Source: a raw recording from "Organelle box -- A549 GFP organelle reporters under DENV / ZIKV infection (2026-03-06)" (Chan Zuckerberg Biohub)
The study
Live A549 human lung adenocarcinoma cells, each well carrying one GFP-tagged organelle marker, were imaged in 3D every 6 h on a spinning-disk confocal, in two uninfected wells, one Dengue-infected well and one Zika-infected well. With this marker there are 17 uninfected, 9 Dengue and 8 Zika fields; fields of one well may overlap and are not independent replicates.

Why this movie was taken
It is one uninfected control field (well B6), a baseline for the infected wells. Left panel: GFP-tagged PEX3, a peroxisome marker, as a maximum projection that may not span the whole cell depth, reduced in size, gamma 0.7; the brightest parts can saturate. Right panel: label-free phase of the same field, one plane, reconstructed from brightfield. Scale 0.353 µm per pixel. There are only 4 frames, at 0, 6, 12 and 18 h after the first; filming began a few hours after virus was added to the infected wells. Cells can move, divide or detach unseen between frames. Contrast is fixed; bleaching, drift and focus are not corrected. The machine-predicted nucleus and membrane channels are not shown.

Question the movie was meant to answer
Without virus, do the amount, brightness and arrangement of the PEX3 signal, and the number and shape of the cells, change over 18 h, and if so how?

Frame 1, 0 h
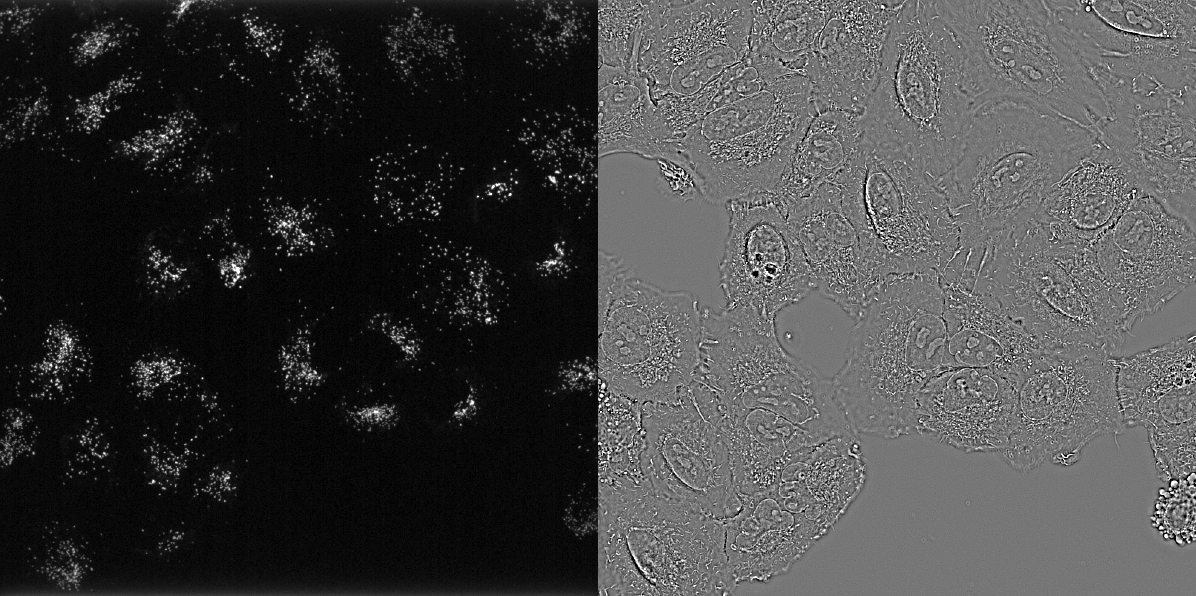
These A549 cells carry PEX3-GFP in their peroxisome membranes. PEX3 docks PEX19, the chaperone that delivers newly made membrane proteins, so it is needed to build and maintain the organelle. Peroxisomes shorten very-long-chain fatty acids, help make ether lipids and handle hydrogen peroxide. They grow and divide, ride mainly on microtubules, and are removed by pexophagy. They also host MAVS antiviral signalling. In other work, dengue and Zika capsid binds PEX19 and peroxisomes decline, although for Zika capsid the loss does not need that binding (PMC8874546). This uninfected field tests how much the population drifts without virus.

At the start, the cells form a subconfluent epithelial sheet, with spread, touching cells and broad free edges around open substrate, about a fifth of the field, so there is room to spread and divide. Most nuclei are oval with clear nucleoli, and I see no clear mitotic figure. One rounded cell at the sheet's edge is covered in blebs. It may be stressed, dying, or blebbing as living cells can when they detach, divide or respread; it still holds discrete, rather dim puncta, so one frame cannot settle its fate. Another cell beside a gap holds large dark inclusions of uncertain nature.

PEX3 marks many separate puncta per cell with little diffuse signal, so most of the detectable tag is on peroxisomes. Some cells gather them beside the nucleus; others scatter them widely. The tightest, brightest clusters may reflect thicker cells, where projection stacks organelles, or differing expression. Heterogeneity is therefore already present without infection.

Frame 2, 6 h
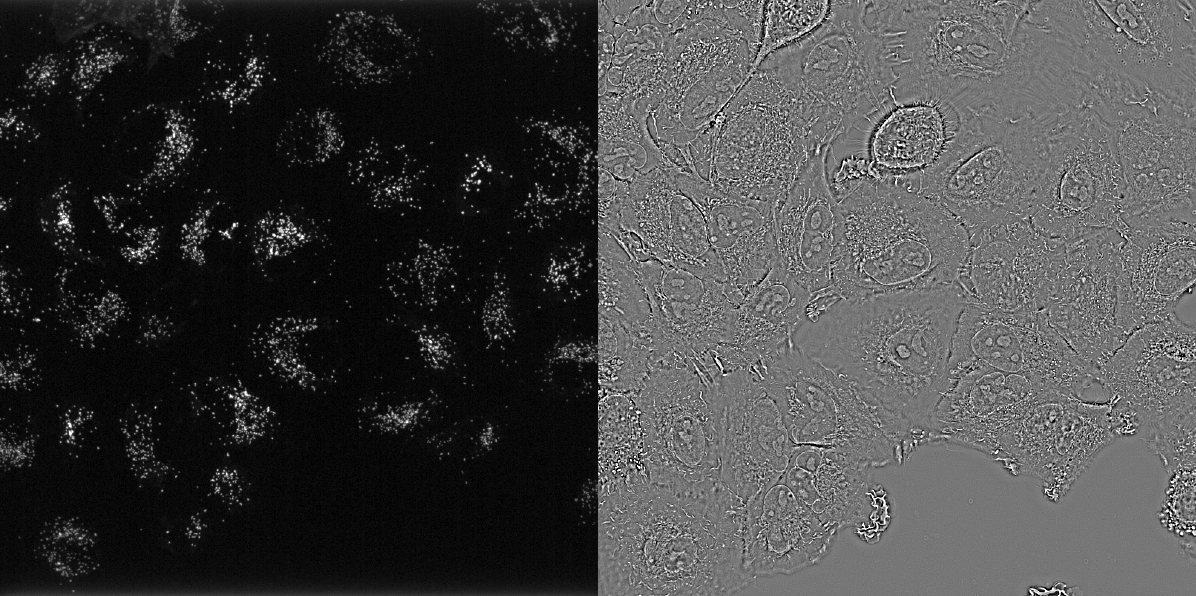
The uninfected sheet is closing its gaps. The large free space at one side and the small gap beside the inclusion-bearing cell are now covered, while the lower margin stays open and scalloped, with ruffled edges. Spreading and crawling probably did most of this. Division or cells entering from outside the field could contribute, since neighbours have rearranged too much to match every cell across 6 h. I can no longer identify the inclusion-bearing cell.

One cell has rounded up, with fine retraction fibres still anchoring it. It may be near mitosis or simply contracting, as no condensed chromosomes are clear. Another has contracted and trails a long tail.

PEX3 puncta now occupy the newly covered ground, so the wider signal mainly reflects cells arriving. Within cells, peroxisomes remain discrete and similarly bright, with no evident loss. Several populations curve around one side of a nucleus, probably following microtubules and available cytoplasm. One compact, branched bright group may be clustered or elongated peroxisomes. Faint diffuse signal near the upper border is an exception, perhaps mislocalised tag or autofluorescence.

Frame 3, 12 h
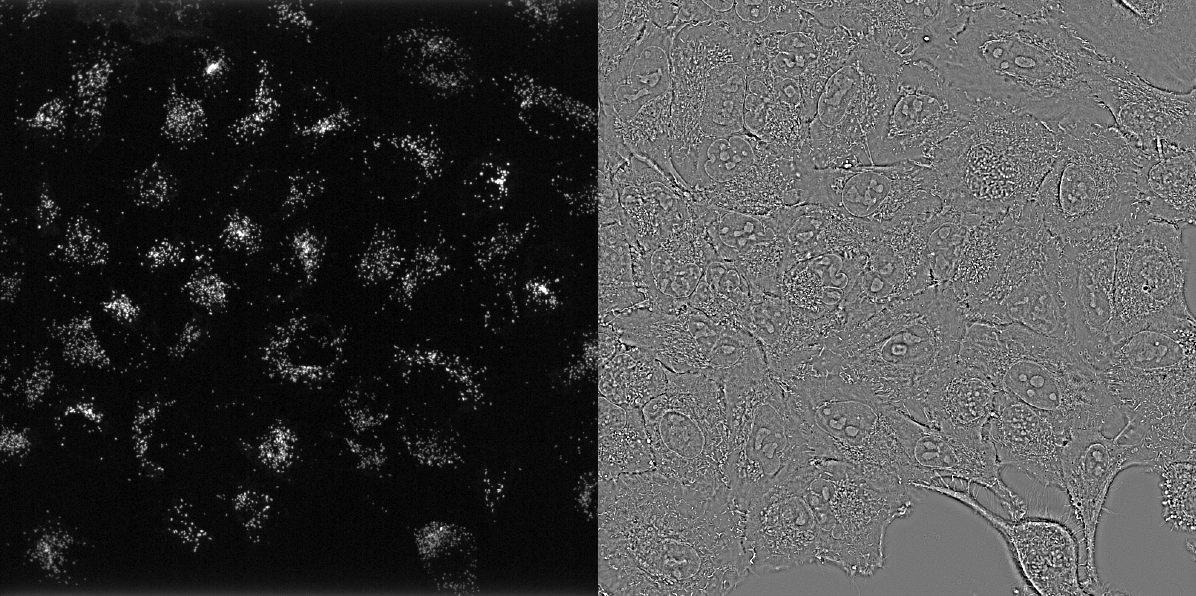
The uninfected sheet is becoming more crowded, and at least one cell is dividing. A broad, still-spread cell, probably the same one seen there before, has lost its distinct nucleoli, and its nucleus, about 19 µm across, is filled with coarse thread-like texture. That is what prophase chromatin looks like in label-free contrast; peroxisomes lie around this body but hardly inside it, which supports its being the nucleus. They form an arc on one side, still as separate puncta.

Where broad cells lay at 6 h, the interior now holds more, smaller cells: nuclei in the field rise from about 37 to about 50, and the ground per nucleus falls by roughly a fifth. Division therefore contributes, though migration into the field could too. The rounded cell is no longer recognisable, so whether it divided, respread or left is unknown.

The lower free space has shrunk by about half and its margin has been remodelled: cells there are drawn into long, taut processes, and one now bridges the open substrate. Crawling against persistent adhesions would produce this shape. That cell holds many puncta over a faint haze, perhaps because it is thick.

Within cells, peroxisomes remain discrete and of similar brightness, with no general loss. Their packing is on average unchanged although cells are smaller; a few tight clusters are very bright. The branched group seen at 6 h cannot be followed, so I cannot say whether it dispersed or divided.

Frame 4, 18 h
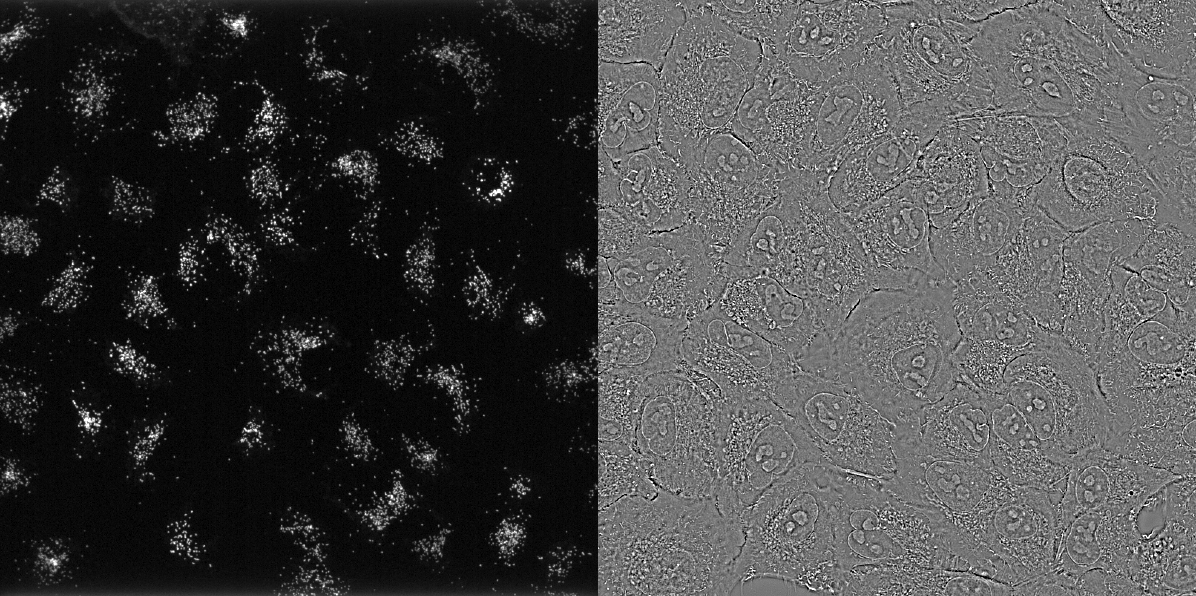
The uninfected sheet has become nearly confluent. Cells now cover almost all of the lower free margin, leaving only small openings, and the stretched cell that bridged it is no longer recognisable. Its neighbours probably crawled and spread into the space, perhaps helped by division or entry from outside the field. Where the prophase-like nucleus lay at 12 h, two smaller cells now sit side by side, each with its own nucleus and compact group of peroxisomes. They are probably its daughters, although the division itself fell between frames; in other mammalian cells, peroxisomes gather at the spindle poles and are shared between daughters (PMC2633614). I see no clear mitotic figure now, and most nuclei remain oval with distinct nucleoli.

PEX3-positive peroxisomes have followed the cells into the covered ground. They remain discrete, with no general fading or collapse, so pexophagy or loss of the tag has not visibly outpaced their maintenance. Their arrangement does change in single cells: in a large central cell, probably the same one as at 12 h, a loose ring has become an arc beside the nucleus, while a bright, incomplete ring near the other side of the field now encircles its nucleus more fully. Microtubule transport and changing cell shape could do both.

Over 18 h, the baseline is therefore crowding and rearrangement, with heterogeneous but broadly stable peroxisomes.

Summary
PEX3 sits in the peroxisome membrane and helps bring in other membrane proteins, so its puncta report where each A549 cell keeps its peroxisomes, though not what they do. At 0 h the uninfected cells form a sheet with wide free edges, about a fifth of the field. By 6 h they have covered the large side gap and the inner gap, probably by crawling and spreading. By 12 h the interior holds more, smaller cells, one with a prophase-like nucleus, while long processes bridge the remaining space, itself about halved. By 18 h the sheet is nearly confluent, and two smaller cells lie where the prophase-like cell was. Division therefore adds cells; migration into the field could add others.

Peroxisomes travel with their cells, remain discrete, and show no general loss. Single cells rearrange them between arcs, rings and compact groups around the nucleus. The cell covered in blebs at 0 h appears to persist, granular and with puncta, at 6 and 12 h, so it had probably not died by then.

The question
Mostly answered for this field. Without virus, nuclei in the field rise from about 33 to 37, then to about 50 at 12 and 18 h (counted by eye, so good to a few), and ground per nucleus falls by about a fifth. Total PEX3 signal rises by about 40% and resolved puncta by about 22%. Median punctum brightness stays within about a tenth, slightly higher at 18 h. Local packing of puncta does not change (distance to the tenth neighbour about 6 µm throughout), so there is no consistent shift toward compact, perinuclear groups, only strong variation between cells. Three other uninfected fields, from both wells, also fill in, gain puncta and signal, and keep brightness and packing nearly constant.

Peroxisome amount per cell is only bounded. Signal per nucleus shows no steady trend, and resolved puncta per nucleus fall by about a fifth, perhaps because division shares them out or projection merges neighbours. Depth may be missed and bleaching is uncorrected.

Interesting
1. One cell near the side of the field seems to keep coarse, sparse peroxisomes in all four frames, some two dozen puncta about twice as bright as the field's median, encircling its nucleus by 18 h. This could be a stable state of high tag expression, clustering or reduced fission. Identity is moderately sure, cause unsure. Frequent imaging, PMP70 staining and DRP1 or PEX11β measurements would test it.

2. Faint diffuse signal with a cell-like outline persists near the upper border at 6, 12 and 18 h, perhaps already at 0 h, with scattered dim puncta over it. It may be mislocalised tag; in other work, strongly expressed PEX3-GFP reaches mitochondria even in cells with peroxisomes, and goes there first in PEX3-deficient cells (PMC4172262). Low confidence, since autofluorescence fits too. An untagged control, catalase staining and a mitochondrial marker would separate these.

3. A broad central cell, probably the same from 0 to 18 h, changes its peroxisomes from arc to ring to arc as neighbours crowd in, while its resolved puncta stay at roughly 70 to 85. Contacts or centrosome position may steer them. Moderate confidence in the change, low in cause. Test with centrosome labelling, nocodazole and controlled plating density.

